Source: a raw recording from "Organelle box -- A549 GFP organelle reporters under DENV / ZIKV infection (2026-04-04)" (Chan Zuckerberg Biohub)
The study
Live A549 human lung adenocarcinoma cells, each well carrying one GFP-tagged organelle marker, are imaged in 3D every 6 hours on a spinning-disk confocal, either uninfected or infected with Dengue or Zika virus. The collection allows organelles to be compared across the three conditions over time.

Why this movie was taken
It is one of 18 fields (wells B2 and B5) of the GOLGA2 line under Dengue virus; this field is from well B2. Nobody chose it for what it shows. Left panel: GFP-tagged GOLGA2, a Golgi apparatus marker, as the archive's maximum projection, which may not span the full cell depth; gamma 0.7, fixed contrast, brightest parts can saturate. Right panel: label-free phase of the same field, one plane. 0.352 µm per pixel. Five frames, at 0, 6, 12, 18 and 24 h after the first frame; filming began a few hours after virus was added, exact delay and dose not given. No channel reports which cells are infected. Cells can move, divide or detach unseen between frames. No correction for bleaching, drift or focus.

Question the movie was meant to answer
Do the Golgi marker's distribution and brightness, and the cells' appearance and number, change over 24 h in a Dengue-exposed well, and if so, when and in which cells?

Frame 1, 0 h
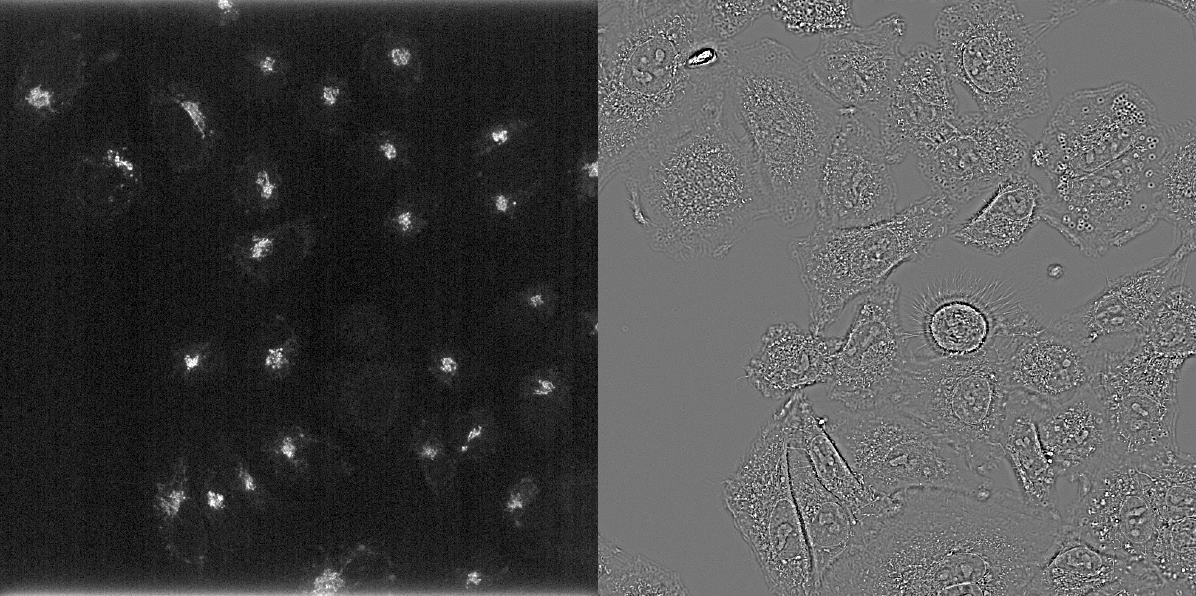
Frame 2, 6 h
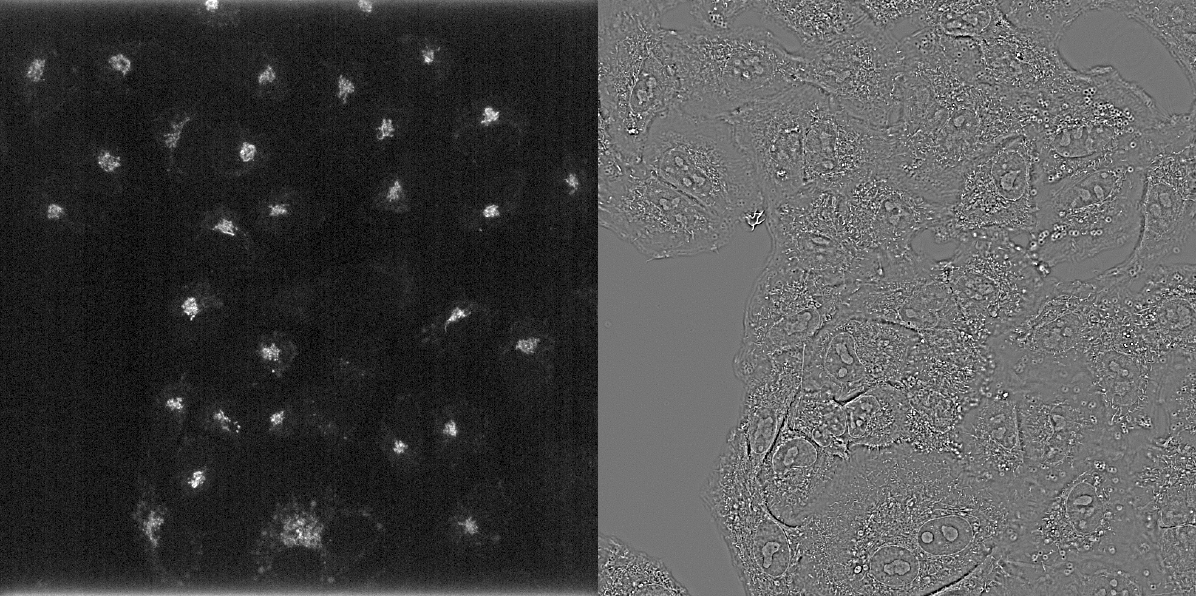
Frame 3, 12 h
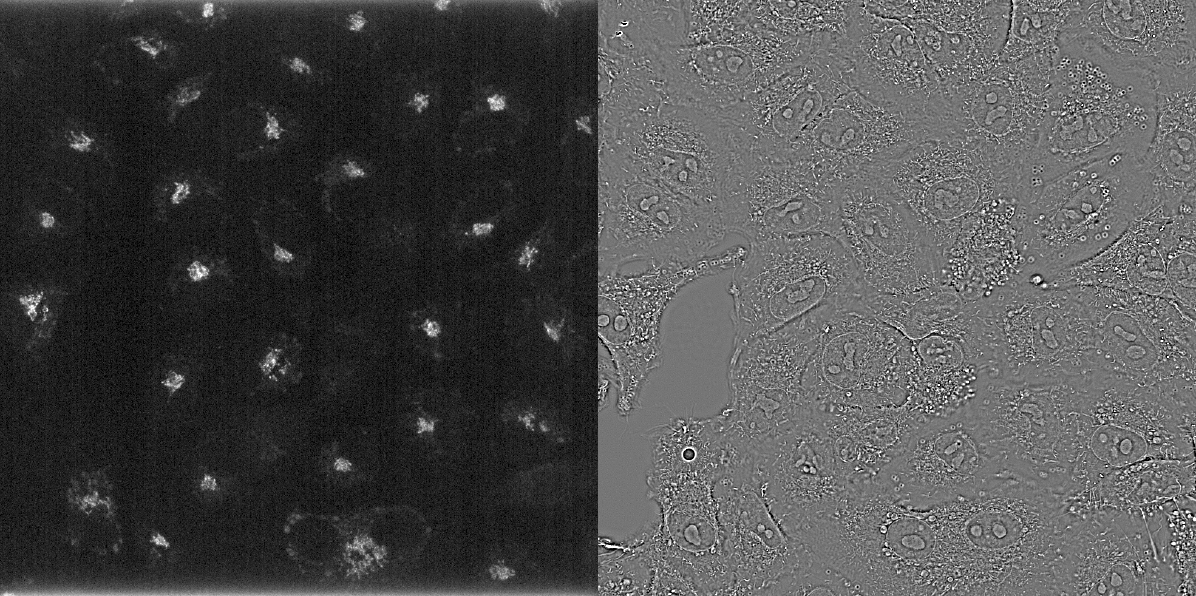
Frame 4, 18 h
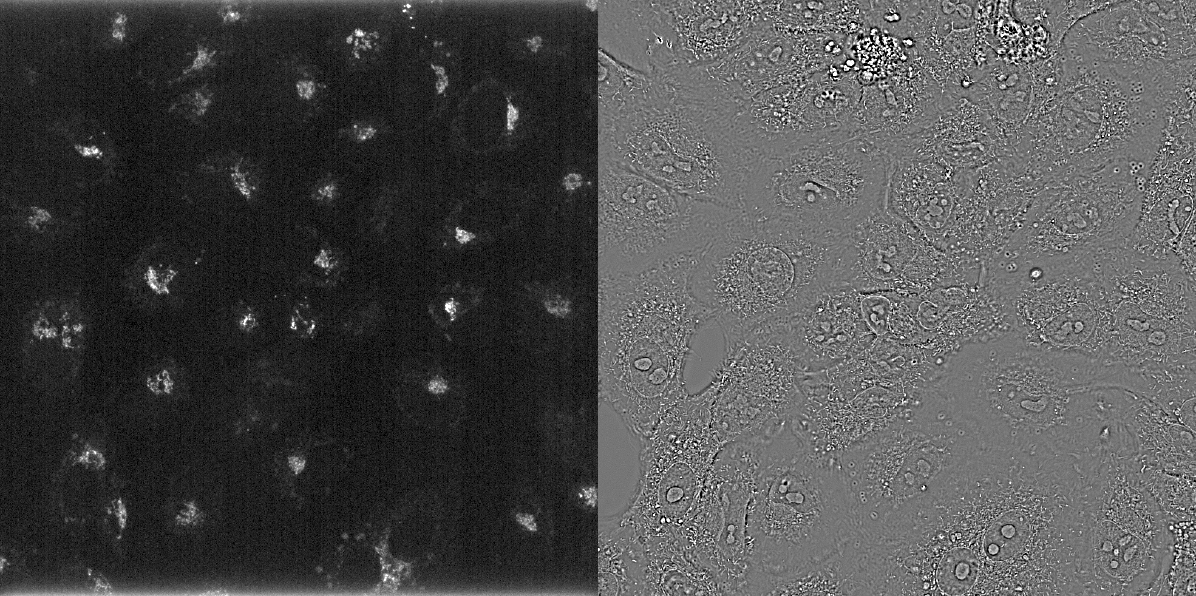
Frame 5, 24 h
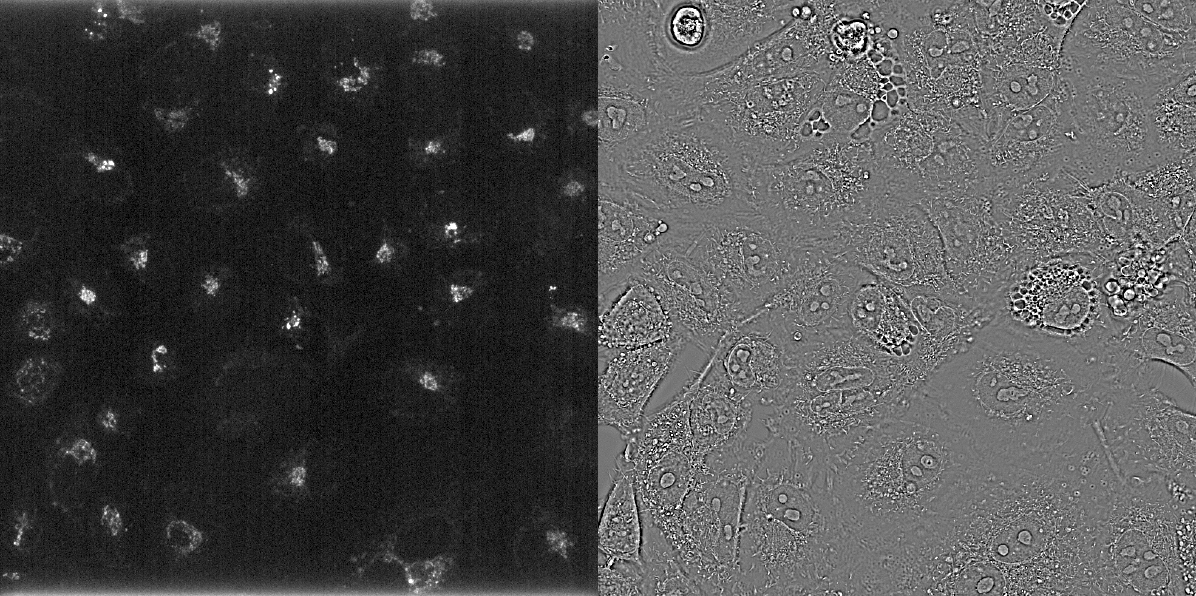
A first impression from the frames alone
Tightly packed honeycomb vacuoles appear within one 6 h interval. At 24 h parts of at least four cells are filled with large, mutually deformed phase-visible vacuoles that were not seen in this form at 18 h. They differ from the discrete droplet-like bodies present from 0 h, were absent from three uninfected fields, and recur in another field of this well. Swollen ER (paraptosis-like), macropinosomes or endolysosomes could all do this. A change that fast and confined to a few cells suggests a threshold event rather than gradual accumulation. A link to Dengue is plausible but not shown.

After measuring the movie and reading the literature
Honeycomb fluid vacuoles in a few Dengue-well cells
In two fields of one Dengue-exposed well, about 5 of 74 lung cells had filled with tightly packed, fluid-looking bubbles by 24 h; none were seen in two uninfected fields, but none in one field of a second Dengue well either, so a link to Dengue is untested.

First, what is missing. No viral antigen, ER, lysosome, lipid or fluid-uptake stain exists in these movies, so cause and compartment are untested, and the one replicate-well check came out negative. What follows is a sighting in 5 cells from one well.

The sighting is real. At 24 h in a Dengue-exposed well, A549 cells carry tightly packed compartments with bright walls, dark lumens and flattened shared faces. There are four sites, against 35 Golgi objects: a tract beside an upper-centre nucleus, a ringed cell, a central cell and one at the top edge. The ringed cell's neighbour is better read as blebbing and dying. Compartments are about 3-4 µm across and up to 7-8 µm, by rough segmentation.

These are not the early droplets: in the same plane nucleoli and droplets are bright and the lumens dark, as watery vacuoles should be. The Golgi marker sits beside the vacuoles, in ordinary total amount. The phase panel is one reconstructed plane, so projection cannot have made the honeycombs, and no averaging over time is described. Reconstruction could distort contrast, but sharp neighbours argue against that. One plane may miss vacuoles at other depths. The GFP projection could hide wall labelling by depth or dimness.

Timing is softer than claimed. The ringed and central positions looked ordinary at 18 h, but DENV_4 already had a vacuolated cell at 18 h and the main field some dark holes. Threshold and steady growth cannot be separated.

Link to Dengue: 5 of 107 cells in three Dengue fields, 0 of 87 in two uninfected fields, two-sided p about 0.07 even if cells were independent. All five are in well B2; B5 gave 0 of 33, which chance alone would give about 15% of the time at B2's rate. Zika gave 0 of 29, with one ambiguous cell. B5 does show the rise in dying-cell texture seen in B2 (about 1.9% of area, against about 0.1% uninfected), so death without honeycombs occurs. Two vacuolated cells lie against dying cells, so debris uptake or local stress remains a serious rival.

The kind is known: Dengue exposure vacuolates blood monocytes, Zika makes ER-derived vacuoles, and A549 make macropinosome vacuoles with a drug. What is left is a possible new cell type for Dengue. I put 50-55% on Dengue exposure as direct or indirect cause. Decisive: the archive's NCLN and LAMP1 lines at 18-24 h, blinded counts over all 18 fields per condition, and an antigen stain.

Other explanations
1) Lipid droplets: against, the lumens are dark where droplets and nucleoli are bright in the same plane, and polygonal; no lipid stain; <5%.
2) Golgi swelling: against, GOLGA2-GFP is a mass beside the vacuoles; other Golgi or post-Golgi membranes not excluded; about 5%.
3) Imaging or focus artefact: against, walls, nuclear envelopes and nucleoli are sharp together and neighbours look normal; <3%. Out-of-focus dark speckle over clumps in DENV2_3 and ZIKV_6 was not counted; if some of it were vacuoles below the plane, the negatives would be undercounts.
4) Well-specific stress or uptake of debris from nearby dying cells: for, the tract abuts a dead rounded cell and the ringed cell a blebbing one, and B5 is negative; against, B5 also has dying cells without honeycombs; about 30-35%.
5) Sporadic low-rate vacuolation of A549 unrelated to virus: 0 of 87 uninfected cannot exclude a rate near 3% (rule of three); isolated small dark vacuoles occur in uninfected_8 at 24 h; about 15%.
6) Threshold event: not testable at 6 h sampling; the 18 h intermediates and graded vacuole sizes fit progressive enlargement or fusion equally well.

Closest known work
Nearest opened: PMC8121593 (passages read): Dengue-exposed whole blood, vacuolated mononuclear cells 82.5% against 24.1% mock at 24 h, linked to TNF-alpha. Same virus and time scale; differs in cell type, fixed Giemsa stain, no detected virion release.
PMC6971992 (passages read): review; extensive ER-derived vacuoles and paraptosis-like death in Zika-infected cells, little affected by pan-caspase inhibition. Same kind of change in a sister virus; compartment established there, not here.
PMC7508361 (passages read): Zika-infected human myoblasts, strong vacuolization by electron microscopy at 48 h. Different virus and cell.
PMC9267113 (passages read): drug-induced, Lucifer yellow-filled macropinosome vacuoles in A549 within 4 h. Same cell line, no virus.
PMC9640912 (opened, searched for vacuole, swelling, dilation, A549: no match): live ER reporter during Dengue infection.
PMC5470047 (Monel 2017, Zika massive vacuolization): tried, not in the open collection; known here only through the papers above.
Left as new: only the sighting of honeycomb vacuoles in live A549 in a Dengue-exposed well, 5 cells, one well, cause untested.

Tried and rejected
Two detectors rejected: enclosed dark spots and a 16-sector ring test with clustering. Both fired mainly on blebbing or dead cells and missed most large compartments; both also scored uninfected frames above zero (11-20 and 10-11 hits at 24 h, against 33-61 in B2, 23-27 in B5 and 18-29 in Zika), so they do not separate honeycombs from death. The stricter detector is specific but undercounts.
Lower Golgi signal in honeycomb cells: tested, not supported. Summed GFP is at the 43rd-71st percentile of the field; only the giant DENV_4 cell has a spread Golgi (85th percentile in area), n = 1 and partly saturated.
Field overlap as the reason for the repeat: tested, no sign of it; overlaps narrower than 60 pixels were not tested.
A sixth decoded folder (other9) was in /data although I did not open it; its files were hashed in a listing but no image from it was used.

